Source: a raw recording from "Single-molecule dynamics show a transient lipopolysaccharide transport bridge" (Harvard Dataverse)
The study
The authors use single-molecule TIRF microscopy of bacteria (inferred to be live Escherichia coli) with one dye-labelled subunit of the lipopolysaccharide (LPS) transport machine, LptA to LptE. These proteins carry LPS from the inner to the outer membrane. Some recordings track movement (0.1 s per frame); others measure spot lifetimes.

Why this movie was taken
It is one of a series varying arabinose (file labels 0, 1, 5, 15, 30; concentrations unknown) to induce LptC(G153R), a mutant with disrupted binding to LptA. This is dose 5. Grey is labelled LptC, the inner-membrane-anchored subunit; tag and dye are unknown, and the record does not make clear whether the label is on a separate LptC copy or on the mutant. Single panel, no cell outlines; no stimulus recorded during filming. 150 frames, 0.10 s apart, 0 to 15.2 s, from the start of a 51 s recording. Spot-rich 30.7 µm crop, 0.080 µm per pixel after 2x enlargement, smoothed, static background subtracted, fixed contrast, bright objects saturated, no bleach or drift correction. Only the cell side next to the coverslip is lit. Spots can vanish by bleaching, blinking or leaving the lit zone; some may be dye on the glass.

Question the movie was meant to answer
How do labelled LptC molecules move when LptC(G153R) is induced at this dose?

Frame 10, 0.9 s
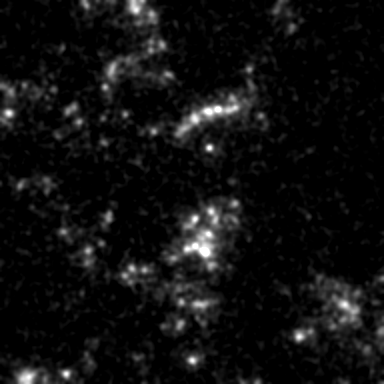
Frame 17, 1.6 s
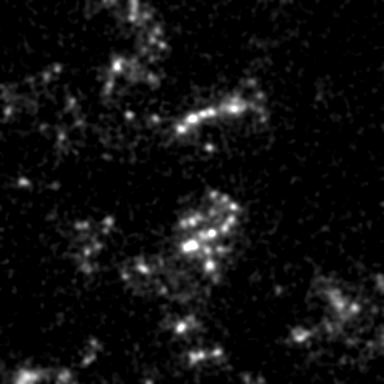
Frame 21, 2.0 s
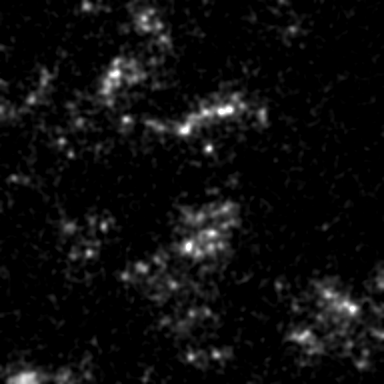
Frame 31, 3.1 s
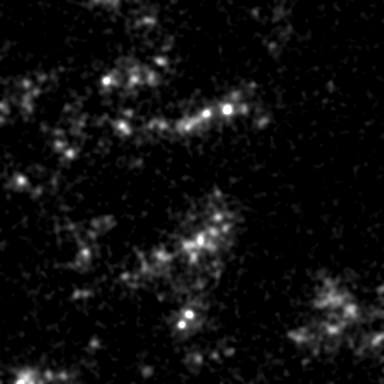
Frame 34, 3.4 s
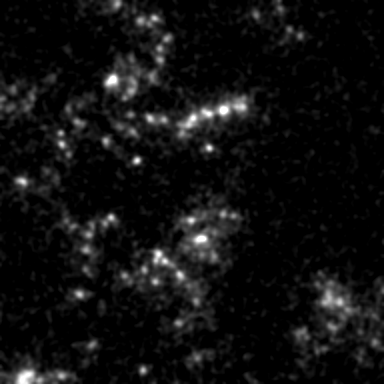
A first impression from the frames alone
One end of a short isolated cell is reoccupied by LptC throughout the film. Seen: LptC appears at almost the same place at 0.9 to 1.2 s and 6.9 s, and in most sampled frames from 8.2 to 15.2 s. It is compact and bright at 9.1 to 9.9 s. Other LptC spots form a short row reaching about 2 µm to one side, so the favoured place seems to be one end of a small rod. The notes treated these holds as separate events and did not link them. Inference: a lasting capture site, such as one or a few LptA-LptD/E translocons near a pole, could rebind passing LptC. A pole pressed closest to the glass, or a blinking dye beside the cell, could look the same. The sparse labelling makes this a cleaner place to test capture than the crowded patches.

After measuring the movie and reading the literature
Favoured cell end is not one fixed site
In one bacterium, one end lights up with the transport protein LptC for much of the film, but the bright place moves by nearly half a micrometre and its first position is never the main one again, so the film does not show one lasting docking site.

The tests that would prove a translocon capture site could not be run: there is no LptD or membrane image, no outline for this movie and only 15 of 51 s. The test that could be run, whether one place is reused, came out against the claim.

LptC sits in the inner membrane and feeds LPS to a bridge ending at LptD/E. The first reader proposed that one end of a small isolated cell keeps recapturing LptC at one place.

In this one cell the end is favoured. It is about twice as bright as the rest, has a clear spot in 85% of frames against 55%, and contains the brightest point in 72% of bright frames. That share is unusual: 1 of 15 comparison cells reached it, although 3 of 15 were as lopsided in mean brightness. A slow-diffusion simulation reached it in under 1% of runs for 1 s lifetimes and 6-11% for 3 s. Chance alone is therefore not a secure explanation, even for a cell picked by eye.

The place is not constant. The brightest spot is within 200 nm of its first position in 38 of 67 frames before frame 80 and 0 of 66 afterwards; for the later position the counts are 2 of 67 and 41 of 66. The median shift is 464 nm. Whole-field registration moved 0.3 px and the rod's right part did not move. Spots also step 111-146 nm per frame, against 33-58 nm for fixed dots, so a blinking dye is unlikely. Overlapping molecules add to those steps: two spots are seen just before the brightest hold, which saturates.

The best reading is several LptC molecules holding or moving slowly at two or more places in one end. The later hold is compact and lasts seconds, and its cause is untested. The left patch is tilted and could be a separate short cell. If it rocked on the glass near frame 80, a cell-fixed site could have moved with it, and brightness could have changed too. This is not excluded.

Processing cannot easily create the shift, since one fixed background and contrast were used. But smoothing and 2x enlargement merge neighbouring molecules, saturation hides their number, and sampled stills made distinct holds look like one site. The 15 s excerpt limits any claim that a place is lasting.

The nearest paper opened finds LptD at the poles but no new LPS at old ones, so polar docking would be possible. The source paper could not be opened. Nothing new is established here.

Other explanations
1) One lasting capture site fixed in a stationary cell (LptA-LptD/E): about 4%. Against: 38/67 to 0/66 frames at the first place, shift 358-521 nm.
2) Local retention over a wider end region, or two or more sites used in turn: about 10%. For: end share unusual (1 of 15 others). Untested: no LptD or membrane marker.
3) The left end, or a separate short tilted cell, itself moved or rocked near frame 80, carrying a site with it and changing TIRF brightness: about 15%. For: left patch is tilted and a dim gap lies near x 208-212; spots leave the lower left together while brightness rises. Against: right part still, though that does not bind a separate cell; 12 frames had upper spots already before 80; spots near x 205-212 fill the gap late (25 against 3 fits). No phase image to decide.
4) Blinking dye beside the cell: about 3%. Against: steps 2-4 times those of fixed dots.
5) Stage drift or a diffuse bright patch: about 3% together. Against: a check registration; two spots resolved in a check.

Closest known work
Nearest opened: PMC11898776 (passages). E. coli inserts new LPS along the cylinder and at division, not at old poles, while LptD-Halo is present all round the cell including poles. Same: Lpt parts in E. coli. Differs: no LptC tracking, no single sites. PMC5852019 (passages): a colicin-made bridge restricts and clusters TolA and shifts it poleward; the authors suggest LPS secretion could behave similarly. Same: inner-membrane protein held through an outer-membrane partner. Differs: not LptC. PMC5147803 (passages): TonB confined to about 0.27 µm radius; cell curvature has to be modelled. Differs: TonB. PMC5364426 (seen in search, a check, not opened): curvature-driven polar chemoreceptor clusters. PMC10842706 (not opened): source paper. What is left as new: nothing established; an unexplained excess at one end of one cell.

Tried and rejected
Rejected: whole-field drift; one fixed dye; one reused 200 nm site. The two-site fit agreed with a handover but its amplitudes leak between sites 0.5 µm apart: it still gave the lower site 'on' in scattered frames after 80 and the upper site before, so a check counts are preferred. Not run or not possible: the full 51 s, co-imaged LptD or membrane, cell outline for this movie, site-reuse test in other movies. Split time (frame 80) was chosen after seeing the data, so the bootstrap interval is descriptive. Small boxes on dots d3, d4, d6 took in cell spots and were not used. Comparison cells were few and partly hand-picked.

